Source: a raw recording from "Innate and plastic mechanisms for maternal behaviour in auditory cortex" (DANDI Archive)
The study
Mouse pups away from the nest emit ultrasonic distress calls, and virgin females can learn to retrieve them while co-housed with a mother and litter. The authors imaged excitatory or inhibitory neurons in the auditory cortex of female mice during tones, pup calls and tempo-morphed calls, to ask how much call sensitivity is innate and how experience and oxytocin shape it.

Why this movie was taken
It samples inhibitory neurons of mouse NV41 (C57BL/6), a co-housed virgin tested for retrieval every 12 h, here 24 h after her first retrieval; the series also includes baseline and first-retrieval sessions. Calls morphed in tempo (changed interval between syllables) were played; the session label includes 61f, listed as a prototypical call. Sound times are not stored. In vivo two-photon imaging, one grey panel; a cell brightens as calcium rises with firing (indicator not named). Raw frames 957-1190 of 2020 at 3.9 per second; the clip runs 0 to 58.11 s. A 7-frame (1.8 s) running mean and 1.3 px smoothing blur brief events; contrast is fixed; fine flicker is photon noise. No motion or bleaching correction; scale not recorded; the picture may be rotated or mirrored.

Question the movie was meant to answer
Does the brightness of any inhibitory neurons change while morphed calls are played, and if so, which ones and when?

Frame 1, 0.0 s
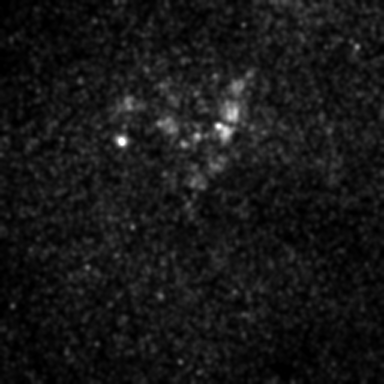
Inhibitory interneurons of the auditory cortex make GABA and set how strongly, and for how long, their excitatory neighbours answer each sound. In other cortical work they are a minority, roughly a fifth or fewer of neurons, and include parvalbumin cells that fire fast, brief bursts and somatostatin cells that act more slowly on dendrites; this movie does not tell us which types are labelled. When such a cell fires, calcium enters through voltage-gated channels and the indicator brightens, then fades over about a second as calcium is pumped out. The experiment asks whether these cells in a virgin that began retrieving a day ago respond to pup calls whose syllable spacing is altered, since call tempo may help define a call worth answering.

At the start, signal comes from a loose group of roughly eight soma-sized patches, with two touching neighbours the brightest and several dimmer ones beside and below them. Much of the surrounding tissue is near background, so cells there are unlabelled, out of focus or quiet. The small, intense spot apart from the group is more compact than the somata, and may be a process in cross-section or an indicator-filled deposit. One frame cannot separate firing from high indicator content, so this is a baseline.

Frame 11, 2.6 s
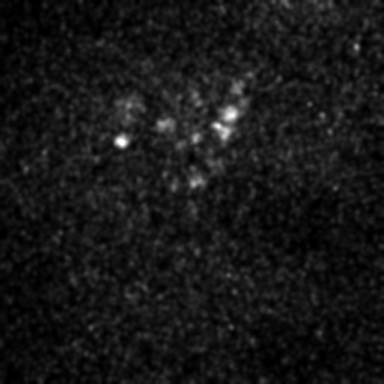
The interneurons show no clear shared response over these 2.6 s. The best candidate for a calcium rise is the upper of the two bright neighbours, which goes from a dim, streaky patch to a more compact, brighter soma from about 1.3 s. A short run of spikes could do this, with calcium entering faster than pumps and buffers remove it. The gain is only about 15%, however, barely more than photon noise alone gives a soma this bright, so I would call firing possible, not shown. The central cell stays level, and the fine shape changes in the fainter cells are of the size noise produces, so they say little about activity or movement.

At the edge of the lower bright neighbour, a small spot brightens by 0.5 s and weakens by 2.6 s, perhaps a process of that cell or of another, though for so small a structure noise could do the same. The isolated spot stays bright, but its core is already at the top of the display range, so a modest calcium rise there would be hidden. It could be a deposit, a filled process or a small active structure.

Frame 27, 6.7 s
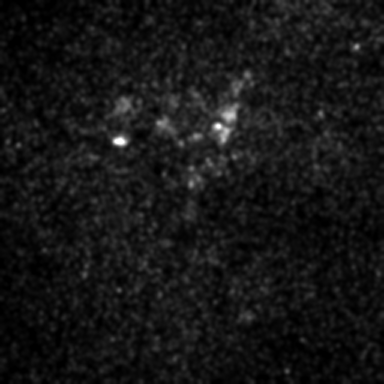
The interneurons again show no common rise. The upper bright neighbour loses about a quarter of its signal between 2.6 and 5 s and then holds as a broader, dimmer soma. If its earlier brightening was a burst, this would be calcium being pumped out; the fall is modest against photon noise, so I hold that loosely. The small spot on the edge of the lower neighbour sharpens to a peak near 5.6 s and is already weaker by 6.7 s. Its swings are no larger than noise gives so small a structure, so they need neither firing in a process nor a change of focus.

The cell above the isolated spot and the small structure between the central cell and the pair are each slightly brighter around 3 to 4.5 s, but not strongly enough to count as a response. The lowest cell, fullest near 3 s, pales afterwards. The tissue slides sideways only slowly, by a small fraction of a soma's width. No sound-driven response can be claimed for any cell yet.

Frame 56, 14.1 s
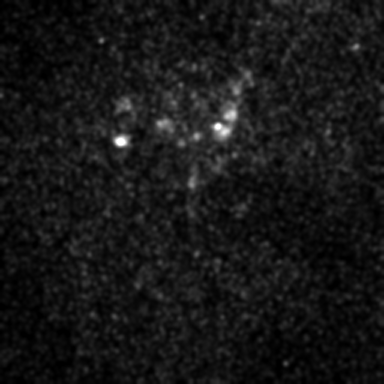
The lower bright neighbour is the best candidate for a calcium rise in this interval. Its soma is at a low near 8.5 s, climbs steadily from about 9 s to a peak near 11.8 s, and then eases back by 13 s. A run of spikes followed by calcium clearance would follow that course, although the swing, some 45% from low to peak, is only a few times the photon noise for a soma of this size.

The upper neighbour is slightly brighter at the same time, near 11.8 s, and is not specially bright at 9.2 s, so the touching pair does not seesaw. The two lie so close that some of one cell's light also falls on the other, which could produce part of this agreement. The edge spot is weak near 9 s and brightest near 14.6 s as the interval closes, later than the soma it touches, so it gives no firm support for a cell and its own process filling with calcium together. The central cell stays roughly level and the cell above the isolated spot does not join in, so there is no sign of a group-wide response to sound.

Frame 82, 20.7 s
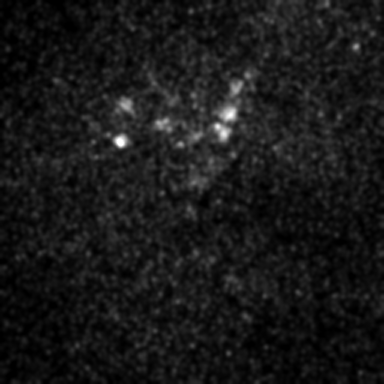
The outer cell beyond the upper bright neighbour gives the clearest single-cell calcium rise so far. It brightens from about 14 s, peaks near 15.9 s at roughly half again its earlier level, and fades by about 18 s, while its neighbours stay level. A brief run of spikes, followed by a second or two of calcium clearance, would do this, and one cell changing alone is hard to explain by movement of the whole tissue.

From about 20.2 s several cells begin to gain signal together. By 20.7 s the cell above the isolated spot has gathered from a diffuse patch into a clear, brighter soma, the upper neighbour is fuller, and the outer cell is rising again. A thin process, faint above the central cell from about 19 s, remains visible, as a dendrite would if calcium rose in it, although a change of depth could also reveal it. The isolated spot does not change with them. This looks like the opening of a common calcium rise, but nothing here says whether a sound started it. The edge spot and the lower neighbour fluctuate within noise.

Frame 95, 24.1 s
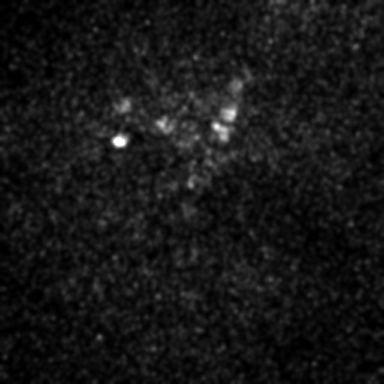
Several interneurons share a calcium rise, the clearest event so far. The cell above the isolated spot roughly doubles its signal by 21.8 s. The small structure between the central cell and the pair gains about 80%, the outer cell about 70%, and the central cell and the upper bright neighbour about 40% each. All peak between about 21.8 and 22.5 s and then fall: the outer cell and the small structure are down within two seconds, while the upper and central cells take longer. The surrounding tissue brightens by about a fifth at the same moment, as fine labelled processes would if they were recruited too.

Firing driven by a common input would do this. The input could be a sound, or an internal one such as a brief arousal: whisker twitches, spontaneous or sound-triggered, engage some auditory cortex neurons in other mice [PMC13326863]. Stronger laser light would have brightened everything, but the isolated spot stays level at the peak and the lower neighbour dims slightly. A sideways jump is absent, and most of the cells keep their outlines. A small change of depth cannot be excluded, since the central cell's outline alters. Many labelled cells fire together here, but no call can be named as the cause.

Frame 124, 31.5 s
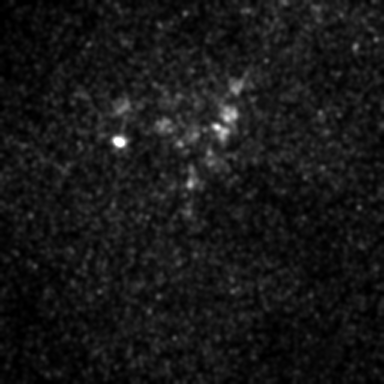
The interneurons do not repeat the strong shared rise near 21.8 s, but two of the cells that took part gain signal again. The central cell builds from about 25.5 s to a peak near 27.1 s, and the outer cell from about 26 s to a plateau at 27 to 28.5 s, each by a quarter to two fifths; the small structure between the central cell and the pair has a brief, weaker bump near 28 s. Partial recruitment of the same cells by a weaker input would look like this, though the whole group together does not rise beyond chance.

Both cells then decline. The central cell reaches its lowest level of the clip so far near 30.7 s and is still pale at 31.5 s, as calcium would fall if firing slowed. The upper neighbour is lowest near 30.5 s as well, and the cell above the isolated spot softens from about 29 s. The lower neighbour and its edge spot stay within their usual noise. No rise can be tied to a call.

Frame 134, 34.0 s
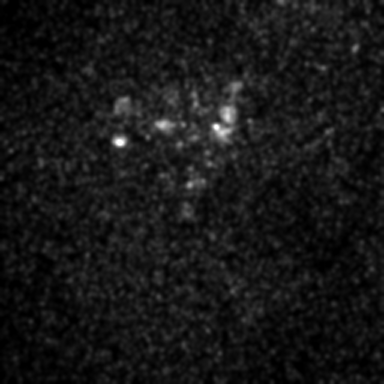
The central cell is the best candidate for a calcium rise in this interval. It changes from a pale, rounded patch to a brighter, narrower core from about 32.5 s and is still climbing slightly at 34.0 s, about a third above its level at 31.5 s. A short run of spikes could do this, and averaging over 1.8 s would blur its onset. The rise reverses the paling I noted at 31.5 s, so that loss was not a lasting drop in activity.

The lower neighbour also gains, from a low near 31 s to a peak near 33 s, and then eases as the central cell keeps its signal. Lower-cell swings of this size are close to photon noise, so I would not claim the two fired together. The upper neighbour smooths into an oval without clearly gaining, and the outer cell fades slightly. The isolated spot loses signal toward 34.0 s, so it is not perfectly constant. The fragments and threads among the fainter structures are no larger than noise and do not show that the tissue moved. No sound response is shown.

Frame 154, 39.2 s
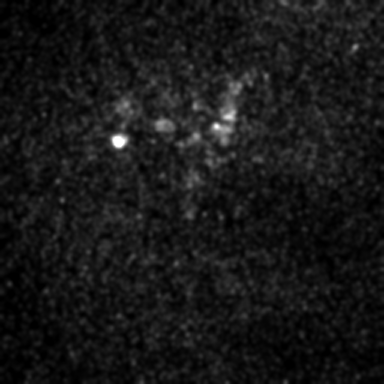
The upper bright neighbour gains a stronger core, peaking near 36.4 s at about 15% above its level around 34 s, and then fades by 38 s. Brief firing followed by calcium clearance could do this, but the gain is small against photon noise. The lower neighbour does not truly join it: its soma is near its usual level at 35.6 s and then dims, reaching its lowest value near 39.2 s. The pair therefore gives no convincing joint rise.

The central cell holds its gain until about 35.5 s, loses its bright core by 36.6 s and is an even, paler oval by 39.2 s. A rise held for about three seconds and then lost is a plausible run of firing followed by clearance, and nothing here requires the tissue to have moved. The isolated spot changes most: dimmest from about 35 to 36.5 s, it then climbs to well over half again that level by 39.2 s. Such a swing could be calcium in a small labelled structure, or a small change of depth, to which small structures are more sensitive than somata [PMC7318612]. No response can be tied to a call.

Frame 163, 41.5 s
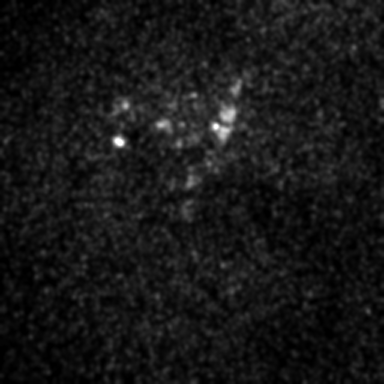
The touching pair of interneurons regains signal from its low near 39 s. The lower neighbour recovers about a third and the upper neighbour about a fifth by 41.5 s, with a dark gap separating the two somata and the edge spot bright alongside. Joint firing to a common input could raise calcium in both. Both cells only return to a little above their usual levels, however, and neither exceeds what photon noise allows, so this is a weak case for a response.

The isolated spot moves the other way. It reaches its highest level near 39.7 s and then loses a third of its signal by 41.5 s. Because its own brightness changes, and not only its outline, it cannot be treated as a constant deposit. Calcium falling in a small active structure would do this, as would a small depth shift; one plane cannot separate them. The central cell turns from an even oval into a smaller, uneven core without a clear net gain, and the outer cell narrows. Without sound times, no change can be linked to a call.

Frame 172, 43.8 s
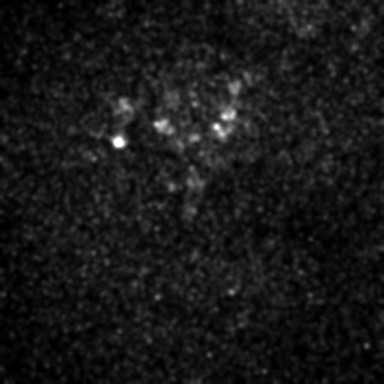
The central cell gives this interval's main calcium rise. It builds a stronger, two-lobed core from about 42.5 s and by 43.8 s is roughly a third above its level at 41.5 s, the brightest it has been in the clip. A run of spikes would do this. The cell above the isolated spot is also somewhat brighter near 42.8 s, and the outer cell gains slightly by 43.8 s, so a weak common input is possible, but the group as a whole does not rise beyond noise.

The touching pair does the opposite. The upper neighbour shrinks to a flatter core between 42.2 and 43.0 s, and the lower neighbour's soma dims to one of its lowest levels by 43.8 s, leaving its edge spot the brightest part. Inhibitory cells in cortex can inhibit one another, so active neighbours could in principle quiet the pair, but that is a guess, and the lower cell's dips are close to noise. The isolated spot becomes larger and brighter from 43.0 s. No call response is shown.

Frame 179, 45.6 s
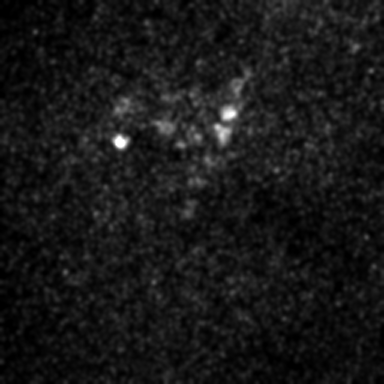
The upper bright neighbour gains signal while the central cell loses what it had gained by 43.8 s. The upper cell builds a compact, strong core from about 44.5 s and peaks near 45.3 s at about a fifth above its usual level. The lower neighbour's soma is refilling from its low near 43.8 s and is wedge-shaped by 45.6 s as its edge spot fades, but it lags the upper cell and has so far only returned to about its ordinary level. Renewed firing could raise calcium in the upper cell; a joint response of the pair is not established.

The central cell falls by nearly a third in about 1.5 s, which fits calcium clearance after its rise or, as a guess, inhibition from active neighbours. The isolated spot is again at a high level near 45.3 s, alongside the upper cell instead of opposite to it, so the two have no fixed relation. The faint rings in the outer cell and near the central cell are no stronger than noise can draw and do not show a change of plane. No link to a call is shown.

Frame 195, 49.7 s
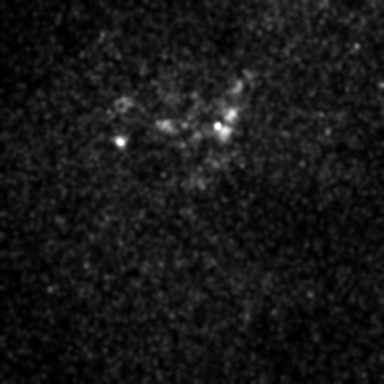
The central cell is the interval's most transient-like change. It climbs from a low near 45.3 s to a peak at about 47.6 to 48 s, some 40% higher, and then softens by 49.7 s. A run of spikes followed by calcium clearance would follow that course, and it is the cell's second such rise in about four seconds. A small spot beside it brightens at about the same time, near 47.6 s, and could be one of its processes, though noise in so small a structure is large. The rest of the group does not join in.

The upper neighbour gives up its gain: its compact core weakens by 46.8 s and stays broader and dimmer, which fits calcium clearance. The edge spot sharpens from 46.3 s and is intense from about 48.4 s, but its changes do not follow the upper cell's in any regular way, so I would not call the two a seesaw. The cell above the isolated spot briefly looks ring-like near 49.7 s, which could be an indicator-poor nucleus or only noise. No call response is shown.

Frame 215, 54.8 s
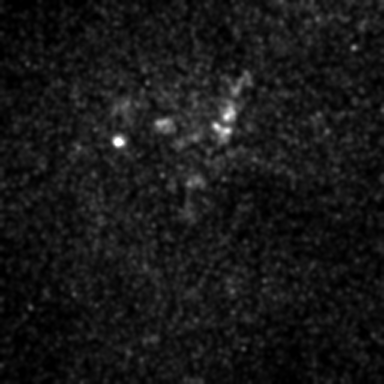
The interneurons show their most widespread gain since the shared rise near 21.8 s, but it is far weaker. The upper neighbour fills out from about 51 s to a peak near 52.2 s, about a fifth above its level at 49.7 s or a little more. The outer cell is slightly brighter near 51.5 s, the cell above the isolated spot near 53.0 s, and the lower neighbour near 53.5 s. Their peaks are spread over about two seconds, whereas the earlier event peaked almost at once, and the group together stays within what chance overlap gives. A weak common input is possible; separate fluctuations explain it as well.

All of these decline by 54.8 s, the upper soma narrowing and the cell above the isolated spot fading into haze, as clearing calcium would leave them. The edge spot loses its peak by 51.5 s and by 54.0 s joins the lower neighbour as a bent bar, so it could be that cell's own process, though overlap is possible. The forked outline of the outer cell and the faint process below the lowest cell are too dim to interpret. No call response is shown.

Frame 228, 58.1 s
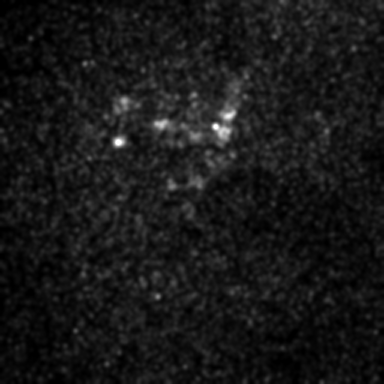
The interneurons end the clip without another clear shared calcium rise, although two separated cells gain signal at similar times. The cell above the isolated spot gathers from haze into a compact soma by 56.3 s, and the upper neighbour fills out by 56.3 to 57.1 s, then flattens by 58.1 s. Brief firing to a common input would fit, but both gains are small, and the first cell stays visible while the upper neighbour declines. The outer cell fades to near its lowest level by the end. The edge spot separates from the lower neighbour's soma as a distinct round point, which weakens my case at 54.8 s that it is that cell's own process.

Over the whole clip, the strongest evidence for activity is the shared rise near 21.8 s, in the cell above the isolated spot, the small structure, the outer cell, the central cell and the upper neighbour. The outer cell near 16 s and the central cell near 27, 35, 44 and 48 s gave weaker rises of their own. Without sound times, none of these can be called a response to a morphed call, and modest responses elsewhere cannot be excluded.

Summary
Inhibitory interneurons in auditory cortex release GABA and limit how strongly and how long their neighbours answer sound. Firing admits calcium, which brightens the indicator until pumps clear it. Here a loose group of about eight labelled structures persisted throughout and shared one clear calcium rise. It began near 20.2 s, peaked at 21.8 to 22.5 s and was largely over by 24 s. The cell above the isolated spot roughly doubled, the small structure between the central cell and the pair gained about 80%, the outer cell about 70%, and the central cell and upper neighbour about 40% each. The surrounding tissue gained about a fifth, probably from labelled processes. The lower neighbour and the isolated spot did not join in. Weaker rises came in single cells: the outer cell near 16 s and 27 to 28 s, and the central cell near 27, 35, 44 and 48 s. The upper neighbour had small gains, the largest near 45 and 52 s. The lower neighbour and the spot on its edge varied little more than photon noise. Most fine changes of shape are also no larger than noise, so they do not show that focus was shifting. Sideways drift was slow and small, but a small change of depth cannot be excluded.

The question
Yes in part: some interneurons change brightness in this recording, and one event stands well above noise. At 21.5 s at least five structures are brighter than at 18.2 s or 24.8 s, while the isolated spot is nearly unchanged from 18.2 s. That argues against stronger laser light, and the absence of a sideways jump argues against lateral movement. The central cell is also brighter at 34.0 s and 43.8 s than at 45.6 s. The touching pair, though brightest, is not the best candidate: only its upper member joined the shared rise, and later joint gains of the pair are not established. No change can be assigned to a call or tempo, because sound times are missing. A single strong event in 58 s could be a response to one sound, or spontaneous activity linked to arousal or a small movement. Modest or brief responses are not excluded; in other work on excitatory cells, population imaging missed most single spikes [PMC8060029].

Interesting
1. The shared rise near 21.8 s recruited separated cells and the tissue between them, but not the lower neighbour. This could be a sound, a brief arousal or a body twitch; spontaneous whisker twitches engage some auditory cortex neurons in other mice, often differently from sound-triggered ones [PMC13326863]. I am confident the rise happened, and fairly confident it is calcium. Sound times, with video of whiskers and pupil, would show which cause fits.

2. The central cell brightened repeatedly on its own, near 27, 35, 44 and 48 s. It could be firing in bursts, either spontaneously or to particular tempos. Confidence is moderate to low, since each rise is only a few times the noise. Motion-corrected traces aligned to sound times, with silent trials as controls, would test it.

3. The isolated spot is not constant: its brightness changes by more than half, highest near 39.7 and 45.3 s, although its core reaches the top of the display range. It could be a small active structure, or a deposit or process moving slightly in depth, so it should not serve as a fixed reference without a check. Imaging at a calcium-insensitive wavelength, if the indicator has one, or a depth stack would separate these.

